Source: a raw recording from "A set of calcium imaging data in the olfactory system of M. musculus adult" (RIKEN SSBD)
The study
Two-photon GCaMP imaging in living adult mice of sensory neuron cell bodies, their axon terminals in glomeruli, and mitral/tufted cells. The collection compares activity during nasal airflow (natural breathing, artificial sniffing or continuous flow) and during odors at several dilutions.

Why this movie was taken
It is one of a series of odor recordings, not chosen for what it shows. The mouse is tracheotomized, with artificial sniffing, one cycle per 0.6 s (inferred). GCaMP3 is taken to be in mitral/tufted cells (dendrites in glomeruli, inferred). Odor: carvone, 1:1000 (from the file name). Stimulus times are not recorded; onset near 55 s is only inferred from other trials of the series. Both panels show the same 509 x 509 µm field. Left: fluorescence in gray. Right: dF/F against the 48-53 s mean (black no change; red, yellow, white increases; blue, cyan decreases). 88 frames, 0.429 s apart, 3-frame running mean, 39.9-77.3 s of an 81 s recording. Spatially blurred; no motion or bleaching correction; too slow to resolve sniffs, so fast flicker or banding may be aliasing.

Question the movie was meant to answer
Does fluorescence change around the presumed odor period, and if so where, when and in which direction?

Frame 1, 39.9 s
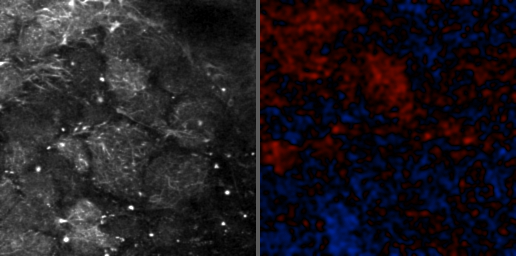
This is the glomerular layer of a living mouse's olfactory bulb, where smell signals first cross a synapse. Each glomerulus gathers axons from sensory neurons that express the same odorant receptor. These axons release glutamate onto the apical dendritic tufts of mitral and tufted cells, while periglomerular and short-axon cells supply local inhibition. GCaMP3, presumably in the mitral/tufted cells, brightens as calcium enters depolarized dendrites; the fine fibres filling the rounded glomeruli fit such tufts, with darker zones between them probably occupied by unlabelled juxtaglomerular cells. Carvone should engage only glomeruli whose receptors bind it, and the recording asks which ones gain or lose calcium against activity that airflow alone can drive; in other work, inhaling clean air both excites and suppresses some mitral/tufted cells [PMC6597857].

The network is now presumably before odor, though artificial sniffing continues. Calcium signal differs only weakly from the later reference period: a brightly labelled, rounded glomerulus sits about 10% above reference and a fibre-rich area near it slightly above, while the most densely labelled glomerulus sits about 7% below. Because these offsets partly follow glomerular outlines, they may reflect unequal ongoing, sniff-driven input, but aliased sniff cycles, slow drift or small tissue movement could produce them too. No odor response can be claimed yet.

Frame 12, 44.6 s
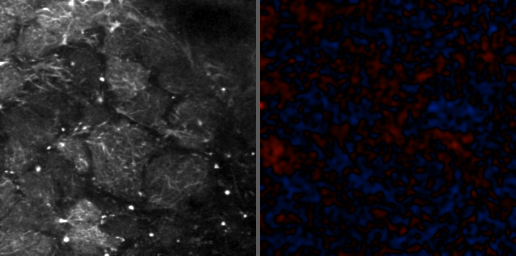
The mitral/tufted network still shows only weak, shifting calcium levels, with no sustained odor-like response. The brightly labelled, rounded glomerulus that stood above reference loses most of that excess within about a second, and the densely labelled one that was below moves slightly above reference twice before settling near it. The earlier offsets were therefore brief fluctuations, which weakens the idea of steadily unequal sniff-driven input.

Two local decreases last longer. A small, dim territory bordering the large fibre-filled glomerulus sits below reference from about 41 to 44 s, by up to about 12%, and a glomerulus with curved fibres follows from about 42.5 s, reaching about 8% below and already recovering. Because the second deficit roughly matches one glomerulus, its tufts may share a lull in excitation: in other work, sister mitral cells are coupled by gap junctions and glutamate spillover. Periglomerular inhibition is another possible cause, but these frames cannot separate it from reduced sensory input or sniff aliasing. Nor do they show suppression by odor, presumably still absent.

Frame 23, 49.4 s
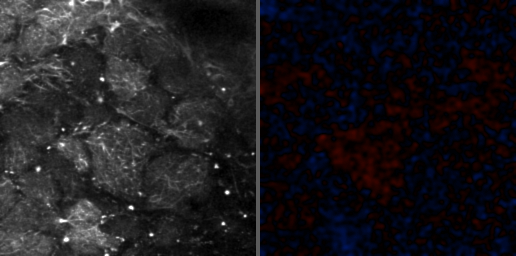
The mitral/tufted tufts of the large, fibre-filled glomerulus carry a weak calcium rise that comes and goes before the presumed odor. It appears by 46.3 s at about 5%, fills most of the glomerulus at 47.6 s, is gone at 48.5 s and returns more faintly by 49.4 s. A fibre-rich strip beside the curved-fibre glomerulus rises with it at 47.2-47.6 s, on top of a fainter lift across much of the field. The adjoining large glomerulus does not share it: its tufts are slightly above reference at 45.5 s but partly below at 47.6 s.

This separation along a glomerular border fits receptor-specific modules with partly independent ongoing input. Sister tufts probably rise together through common sensory axon drive, perhaps evoked by airflow, with glutamate spillover helping. The tissue does not shift sideways measurably, and a shift should give paired edges rather than a filled glomerulus, but aliased sniffing remains possible.

The curved-fibre glomerulus that was below reference recovers and then fluctuates, so its deficit was no lasting suppression. The brightly labelled, rounded glomerulus likewise swings from slightly above to slightly below. Pre-odor activity is evidently unsteady, by a few percent, and an odor response must be stronger or longer than this.

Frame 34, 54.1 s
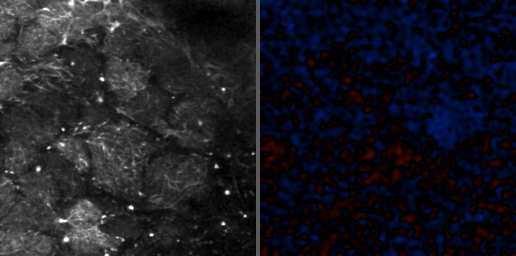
The mitral/tufted network remains in unsteady pre-odor activity, with no sustained carvone-like response. The sharpest change is confined to the small, dim territory bordering the large fibre-filled glomerulus, the one that was low at 41-44 s. Its calcium signal is about 12% above reference at 50.2 s, near it at 51.1 s and about 10% below at 51.9 s. A brief burst of shared sensory input to a few tufts, followed by a lull or local inhibition, could produce this sequence. However, low resting fluorescence exaggerates dF/F here, and the rise itself lies within the reference window, slightly deepening the later dip.

The large glomerulus loses its weak rise by 50.2 s, confirming that it was transient. By 53.2 s, the curved-fibre glomerulus dips again, as it did near 43 s, and stays about 6% low at 54.1 s. Weaker decreases spread well beyond it by then, so reduced common airflow drive or sniff aliasing is as plausible as glomerulus-specific inhibition. Because the same dip occurred earlier and this one precedes the inferred odor onset, it cannot be called odor suppression.

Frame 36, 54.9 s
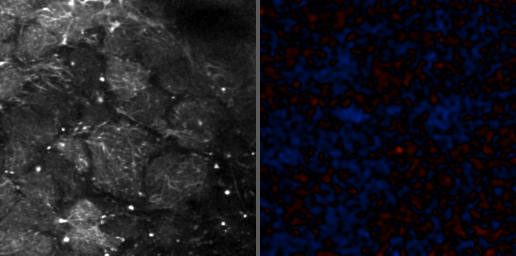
The mitral/tufted network is still in weak, unsteady activity as the presumed carvone onset arrives, and no glomerulus shows a clear odor-driven calcium rise. The glomerulus with curved fibres stays below reference, but its deficit shrinks and breaks up by 54.9 s. The broad decrease among the surrounding glomeruli also thins, so both look more like a passing lull in shared input, or slight focal drift, than lasting inhibition.

Tufts on one side of the large fibre-filled glomerulus are weakly raised at 54.1 s, but by 54.9 s little remains except a small spot near its border. That spot could be calcium in a single dendritic branch, but noise or slight movement of a fine fibre could also make it. The dim territory along the same glomerulus drops below reference at 54.9 s, probably another of its earlier swings. Since the three-frame mean may already include the first moments of odor, suppression there can be judged only if it persists.

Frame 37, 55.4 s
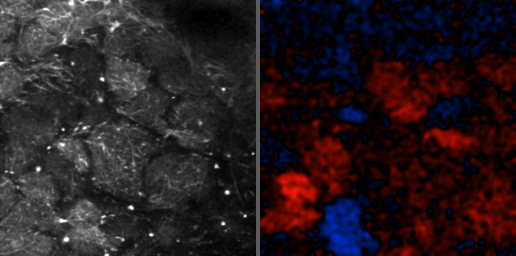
The mitral/tufted network now shifts into a glomerulus-specific pattern that fits the start of its carvone response. Within one frame, calcium rises most in a dim glomerulus beside the densely labelled one, by about 23%, and more weakly in the small glomerulus flanking the large fibre-filled one, the brightly labelled, rounded glomerulus with its neighbour, and the fibre-rich strip beside the curved-fibre glomerulus. Sensory axons carrying carvone-sensitive receptors probably release glutamate onto these tufts, while the large fibre-filled glomerulus barely changes. The apparent order is not a biological ranking: each frame is scanned line by line, and the rise is larger in structures scanned later, so glomeruli scanned earlier may simply not yet have been sampled after onset.

The densely labelled glomerulus loses calcium almost throughout its outline, by about 12%, as its neighbour gains it. This suggests that its ongoing, perhaps airflow-driven activity is being suppressed, by periglomerular or short-axon cell inhibition or by weaker sensory input. Such opposite, glomerulus-shaped changes argue against simple drift. In other work, about a third of mitral/tufted cells show odor-evoked suppression of ongoing activity [PMC6597857]. The dim territory and curved-fibre glomerulus were already low, so their deficits are less certainly odor-driven.

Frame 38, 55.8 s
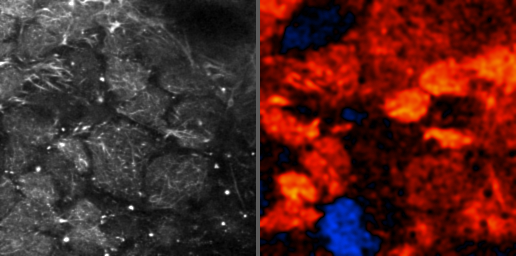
Carvone drive now appears in many more mitral/tufted tufts, and the pattern becomes clearly glomerular. In one frame, calcium climbs steeply in the brightly labelled glomerulus's neighbour, in a previously quiet glomerulus beside that neighbour, in the area toward the field edge, among coarse parallel fibres and in a dim, elongated glomerulus near them. The earlier responders also strengthen. Summed glutamate from carvone-sensitive axons probably depolarizes all of these within a fraction of a second of one another; averaging over three frames and line-by-line scanning spread a near-simultaneous onset, so this is weak evidence for stepwise recruitment.

The large fibre-filled glomerulus stays near reference while the other large one rises only about 14%, so input remains selective. The densely labelled glomerulus deepens to about 16% below reference and stays sharply outlined as its surroundings rise, strengthening the case for suppression, though not its source. The curved-fibre glomerulus returns near reference, so its earlier dip is not sustained suppression, unless the wider rise masks it.

That diffuse rise could be out-of-focus dendrites or sniff-linked input. A thin process near the edge also brightens, probably a single active dendrite.

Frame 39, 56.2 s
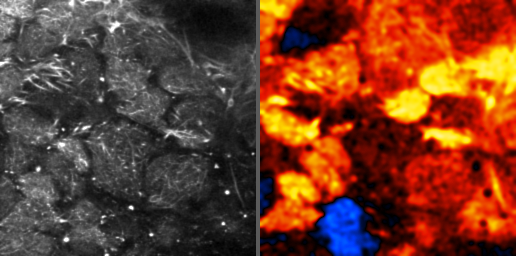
The mitral/tufted response to carvone nears full strength in the glomeruli already engaged. Calcium climbs again by a large step, to about 65-90% above reference, in the brightly labelled glomerulus's neighbour, the responder beside it, the fibre-rich strip, the field-edge area and the elongated glomerulus near the coarse fibres, while their outlines stay put. The brightly labelled glomerulus itself gains much less, reaching only about 27%. Because each image averages three frames, this stepwise climb mostly reflects one fast onset lasting under about a second; sensory axons probably depolarize these tufts almost at once rather than building calcium slowly.

Fibres converging on the responder beside the neighbour rise with it, and so does a small, ring-shaped body nearby that bears a process. They are probably dendrites and the cell body of a tufted cell, so excitation may extend beyond the tufts.

The large fibre-filled glomerulus and the curved-fibre one rise only about 9% and 17%. The densely labelled glomerulus is about 24% low and still fills its outline, so its suppression now spans several frames. By contrast, the dim territory returns near reference and a low patch elsewhere shrinks, so those deficits look transient or masked by the broader rise.

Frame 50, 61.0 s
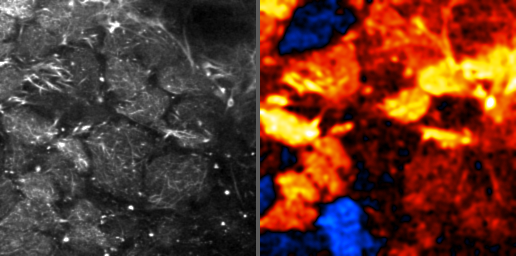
The carvone response peaks near 57 s, then sorts into sustained and brief parts. The brightly labelled glomerulus's neighbour, the responder with converging fibres, the fibre-rich strip and the field-edge area stay well above reference but have lost about 20-40% of their peak rise by 61.0 s, so their sensory axons probably keep releasing glutamate while adaptation or inhibition trims the response. The elongated glomerulus near the coarse fibres hardly declines, holding close to double its reference fluorescence, so it becomes the strongest large responder; its receptors may be driven harder or adapt less. The small body with a process also stays strongly raised, supporting sustained somatic firing of a tufted cell.

The thin process and its dim surroundings fall back by about 58.8 s, from about 73% to 18% in the process. A similar early peak in repeat carvone trials fits a burst locked to onset rather than chance movement. As the diffuse rise fades, the curved-fibre glomerulus sinks toward reference.

The densely labelled glomerulus stays about 24% low. The low patch that shrank at onset spreads to fill much of a second glomerulus, so suppression there now looks sustained, whether from lateral inhibition or reduced sensory input.

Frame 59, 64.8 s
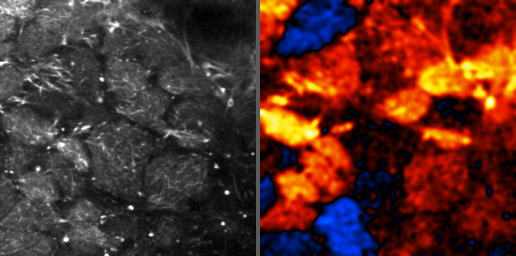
The mitral/tufted network holds its carvone pattern, but excitation weakens at different rates between glomeruli. From 61.0 to 64.8 s the tufts around the coarse, parallel fibres and the brightly labelled glomerulus's neighbour each lose about a third of their rise, and the fibre-rich strip about a quarter. The responder with converging fibres and the field-edge area lose about a fifth, and the strongest responder, next to the coarse-fibre glomerulus, slightly less. Sensory adaptation, presynaptic inhibition of axon terminals or growing local inhibition could produce these differences; in other work, habituation of glomerular responses after prolonged odor reflected reduced peripheral input [PMC4585128].

Suppression changes differently in its two sites. The densely labelled glomerulus eases slightly, from about 24% to 19% below reference, while the second suppressed one deepens to about 15% below and fills out its border by about 63 s. The second deficit may therefore reflect slowly building inhibition, or ongoing sensory drive that keeps falling. The curved-fibre glomerulus hovers at reference, too weakly changed to call.

The same slow decline recurs in repeat carvone trials, and resting fluorescence is nearly flat before odor, so bleaching cannot readily explain it. Whether odor is still present cannot be told from this slow decay.

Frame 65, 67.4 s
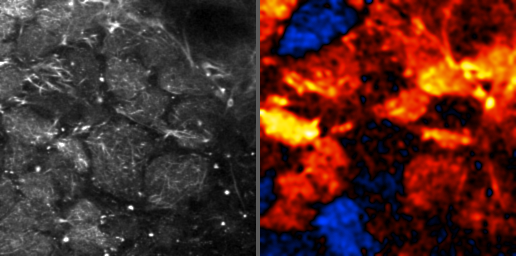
The carvone pattern persists, but its excitatory part is weakening unevenly. Calcium falls most clearly in the responder beside the densely labelled glomerulus, from about 54% to 30% above reference, while the coarse-fibre glomerulus slips only slightly and the strongest responder holds near 80%; the field-edge group also stays well above reference. This fits continued sensory drive with uneven adaptation or local inhibition. However, most of that sharpest fall comes by 67.4 s, and this responder is among the last structures scanned in each frame, so it may show a change arriving late in the frame rather than one peculiar to that glomerulus. Both suppressed glomeruli stay low, though the densely labelled one's deficit also weakens, from about 20% to 15%.

The thin process near the field edge, whose signal had faded after onset, rises weakly from about 65.3 s, from about 12% to 21%, and its dim surroundings rise and then ease. Nearby bright spots keep their place and brightness, so renewed dendritic calcium is likelier than a focal shift, but the rise is small and repeat trials do not show it consistently.

The large fibre-filled glomerulus dips slightly, most widely near 66.6 s, too weakly to call inhibition.

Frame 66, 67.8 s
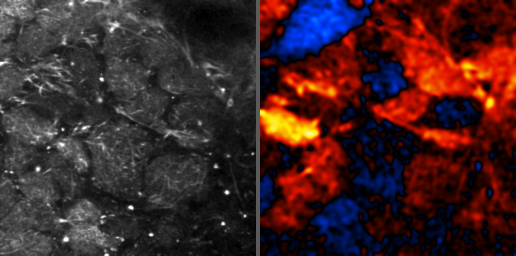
The mitral/tufted network loses calcium across much of the field within one frame, but the loss is uneven and follows glomerular borders. The brightly labelled, rounded glomerulus, between the coarse-fibre one and the field-edge responders, falls from near reference to about 8% below it, as does much of the curved-fibre glomerulus. The other large glomerulus loses half of its weak rise, the field-edge group and the responder with converging fibres lose more than a third, and the strongest responder only about a tenth. A near-simultaneous withdrawal of sensory drive is the simplest cause: repeat carvone trials collapse within about half a second of this time, as a shared stimulus end would predict.

The two suppressed glomeruli now diverge: the second deepens, whereas the densely labelled one moves back toward reference as its surroundings fall. Its ongoing input may be returning or its inhibition easing, so the two deficits probably need not share one source.

A long process bordering the large fibre-filled glomerulus also brightens while the tufts around it dim. It does so at this point in repeat trials as well, and the tissue shifts by less than 1 µm, so the change is probably dendritic calcium rather than focus. The new dips need to persist before they count as inhibition.

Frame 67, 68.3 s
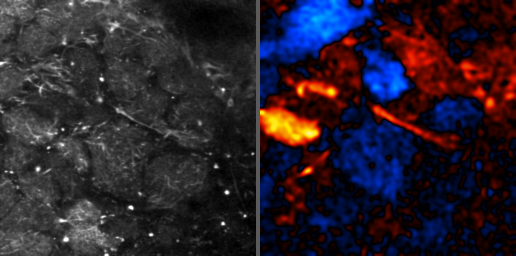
The mitral/tufted network keeps losing calcium, and the drop is broad enough to suggest that carvone drive is ending, though stimulus times are unknown. The field-edge group and the responder with converging fibres fall from about 60% to 12-15% above reference in two frames, and the other large glomerulus reaches reference. Averaging over three frames spreads what is probably one abrupt loss of input. The strongest responder drops only to about 64%, so its axons may still be driven, or it keeps firing.

The new dips deepen rather than vanish: the brightly labelled, rounded glomerulus drops to about 24% below reference, the curved-fibre one fills further, and the large fibre-filled one is now low across most of its outline. Inhibition outlasting the excitation, or reduced airflow drive, could produce this; in other work, glomeruli can be suppressed after odor offset [PMC13066794]. The densely labelled glomerulus moves the other way and nearly reaches reference, fitting release from odor-evoked suppression, while the second suppressed one deepens to about 26% below.

The long process brightens further as the tufts beside it dim, and several finer processes elsewhere hold their calcium through the collapse. Their cells probably keep firing, or are released from inhibition, as odor drive ends.

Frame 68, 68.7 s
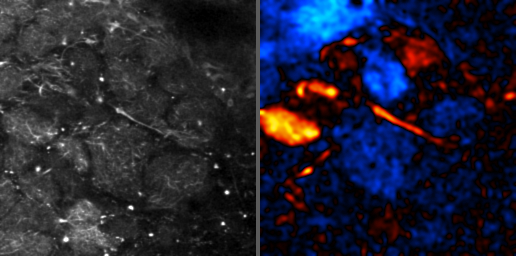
The mitral/tufted network completes the loss of its broad excitation, and what remains shrinks to a few glomerular cores and fine processes, which fits carvone drive ending. The field-edge group falls to reference and the responder with converging fibres almost to it, sparing mainly the tufts beside the low, rounded glomerulus, still about 18% above. The small body, probably a tufted cell, drops from about 42% to 16%, so somatic firing is likely fading with its input. Survival does not follow response strength: the spared tufts were only moderately excited, while stronger responders empty completely, so local differences in drive or inhibition matter more. The strongest responder still holds near 63%.

The rounded, curved-fibre and large fibre-filled glomeruli hold their deficits without clearly deepening. The same three dips appear near this time in repeat carvone trials, so they are tied to the end of the response rather than chance flicker; inhibition after odor or reduced airflow drive could cause them. The second suppressed glomerulus deepens further, losing up to about 40% in its most fibre-rich part, unlike the densely labelled one, which stays near reference.

The long process brightens again, to about 45% above reference, while its surroundings dim. That mismatch also recurs in the repeats, so an active dendrite, excited or disinhibited at odor offset, is the best explanation.

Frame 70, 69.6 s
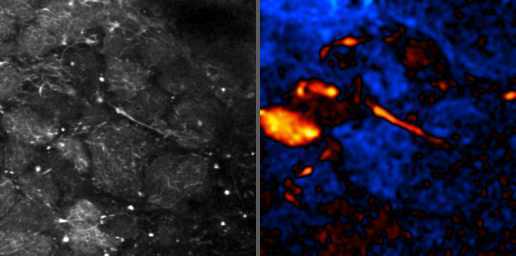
The mitral/tufted network is now losing contrast from both directions, which fits the carvone pattern breaking down. Calcium climbs back toward reference in the second suppressed glomerulus, from about 29% to 14% below, and in the low, rounded one, from about 25% to 14% below, mostly after 69.1 s, and both brighten in the fluorescence image. Restored airflow-driven input or fading inhibition could produce this. The rounded glomerulus's dip therefore looks like a brief undershoot rather than lasting inhibition, and repeat carvone trials show a similarly timed dip and recovery.

Meanwhile, the last raised tufts of the field-edge group lose much of their excess, and a faint decrease spreads around them. Several former responders now sit below reference, including one near the field corner that was strongly excited and is about 22% low, so excitation is giving way to an undershoot. The curved-fibre and large fibre-filled glomeruli stay low, but stand out less from their surroundings. The densely labelled glomerulus and its neighbours show patchy, weak rises, too slight to call rebound.

The strongest responder eases only to about 59%. The long process reaches about 53% above reference and several fine processes stay raised more than a second after the tufts around them emptied, so their cells probably remain active.

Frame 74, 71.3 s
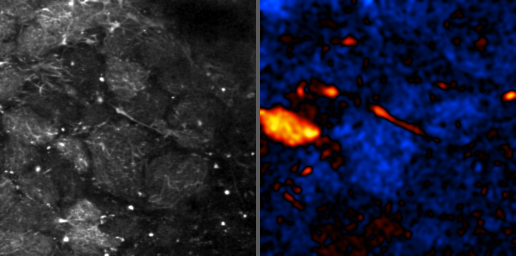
The mitral/tufted network continues to settle, leaving one glomerulus strongly active. The last raised field-edge tufts fade to about reference by 71.3 s. The faint excess beside the strongest responder also thins, and the coarse-fibre group's activity shrinks toward a few bright foci. A compact, cell-body-sized spot at the field edge, raised since odor onset, also stays nearly 50% above reference. The second suppressed glomerulus finishes most of its recovery, so that suppression looks reversible.

The strongest responder barely declines, holding near 58%. The probable tufted cell body emptied within about two seconds of the broad fall, so roughly three seconds of near-steady signal here cannot be indicator kinetics alone. Lingering carvone driving sensitive axons, or persistent mitral/tufted firing, is more probable.

The long process and the other fine processes now lose much of their excess together, as a delayed end to firing would predict. The large fibre-filled and curved-fibre glomeruli stay about 15% low, and several former responders sit 8-20% low. Each repeat carvone trial starts with these glomeruli restored and ends with them low, so bleaching is unlikely, leaving inhibition after odor or reduced airflow-driven input.

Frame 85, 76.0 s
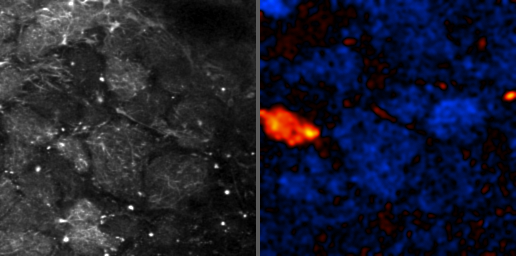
The mitral/tufted network stays quiet, and its last strongly active glomerulus now declines. The strongest responder loses calcium in two small steps, near 72 s and 75 s, from about 58% to 37%, yet it stays well above reference across its whole outline. This is far slower than the cell body and other tufts emptied, so its tufts are probably still driven, by lingering carvone on sensitive axons or by persistent firing. The cell-body-sized spot at the field edge stays raised as well. The coarse-fibre group's remaining foci and the long process fade almost completely, so their activity outlasted the broad collapse by only a few seconds.

The large fibre-filled glomerulus drifts a little toward reference while the curved-fibre one becomes slightly deeper and more sharply bounded by 76.0 s. The difference is only a few percent, within the range of earlier swings. Many former responders also stay about 7-17% low. In other work, glomeruli excited by an odor can be suppressed after it ends [PMC13066794], but here some strong responders return close to reference, so the undershoot is not simply proportional to excitation.

Weak rises of about 5% in the second suppressed glomerulus and the rounded one at 74.3-74.7 s last under a second and resemble earlier spontaneous swings.

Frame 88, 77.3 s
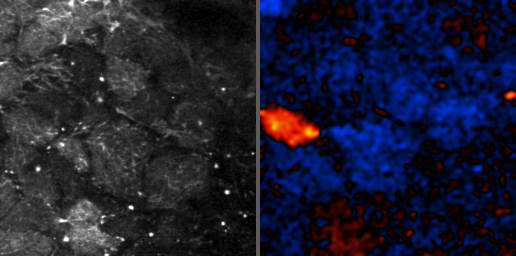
The mitral/tufted network ends the movie quiet but not fully reset. The strongest responder's tufts stay about 37% above reference across their whole outline, with little further decline, and a cell-body-sized spot at the field edge stays about 40% above. That is more than nine seconds after the broad fall near 67.8 s, far beyond GCaMP3 decay, so lingering carvone drive or persistent firing remains the best explanation. Repeat carvone trials leave the same two structures raised, so the persistence belongs to them rather than to a chance burst.

Elsewhere, weak activity still swings. The small glomerulus flanking the large fibre-filled one gains a trace of calcium by 76.4 s and loses it by 77.3 s. The densely labelled glomerulus rises by about 5% from 76.9 s, filling much of its outline, but its pre-odor swings were as large, so this is not rebound.

The large fibre-filled glomerulus sinks again, mostly beside the strongest responder, while the curved-fibre deficit softens at its border. Both stay about 10-15% low, as do several former responders, and they end similarly low in the repeats. A lasting undershoot after odor, through inhibition, intrinsic adaptation or reduced airflow-driven input, fits better than drift or bleaching.

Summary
Each glomerulus gathers sensory axons carrying one receptor type, which excite mitral/tufted dendrites while local interneurons inhibit the circuit. From 39.9 to about 54.9 s, presumed mitral/tufted GCaMP3 showed only weak, changing activity of a few percent. At 55.4 s glomeruli began gaining calcium, and the rise peaked near 57 s, at about double the reference fluorescence in the main responders. Averaging and line-by-line scanning stretch an onset that probably took under a second. Most responders then declined by a third or more while one declined little, and a small body, probably a tufted cell, rose with them. The densely labelled glomerulus lost about a quarter of its signal within its outline while its neighbours gained it, and a second glomerulus sank more slowly. From 67.8 s excitation collapsed widely. A brightly labelled, rounded glomerulus dipped about 25% and recovered within about three seconds, while a long process and other fine processes stayed bright or brightened for a few seconds. Many glomeruli then stayed about 7-20% below reference. One glomerulus and one cell-body-sized spot remained raised at 77.3 s.

Two other carvone recordings of the same field repeat the main pattern: which glomeruli rise or fall, the time of onset and collapse, the rounded glomerulus's dip, the brightening long process and the persistent responder. The tissue shifts by less than 1 µm and bright spots keep nearly the same brightness after the collapse, so focal movement is unlikely to explain these changes, although a small stimulus-locked movement cannot be excluded.

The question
The movie answers this largely. Fluorescence clearly changes around the presumed odor period, in both directions and by glomerulus. Increases begin at 55.4 s, strengthen at 55.8-56.2 s, and dominate many glomeruli until 67.4 s. The densely labelled glomerulus decreases from 55.4 s and nears reference by 68.3-68.7 s. Excitation falls from 67.8 s, but one glomerulus stays raised to 77.3 s. The frame at 54.9 s, with no such pattern, is the useful comparison. Onset and collapse about 12 s apart, at nearly the same times in three trials, point to an external stimulus. Carvone as the cause is likely but unproven: stimulus times are unrecorded, and there is no air-only trial. Bleaching is unlikely to explain the late deficits, because the low glomeruli are restored at the start of each trial.

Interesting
1. One glomerulus stays active more than nine seconds after the broad fall, in all three trials. Its axons may still be driven by retained carvone, or its mitral/tufted cells may keep firing. I am confident of the persistence, unsure of its cause. Imaging axon terminals and tufts together, with measured odor clearance, would separate these.

2. The densely labelled glomerulus is low during excitation and recovers as it collapses, in all three trials. Lateral inhibition may silence its airflow-driven activity, or carvone may reduce its sensory input. I am confident of the decrease; the weak rise at 77.3 s is no larger than its pre-odor swings. Air-only trials, terminal imaging and local GABA blockade would test the cause.

3. The end of excitation has its own pattern: the rounded glomerulus undershoots and recovers, the second suppressed one reaches its lowest point, and the long process brightens. In other work, odor offset evokes activity that partly inverts the odor response [PMC13066794]. I am fairly confident that these changes follow the offset, because they repeat, but not of the mechanism. Imaging interneurons and mitral/tufted cells together, with the odor duration varied, would test it.

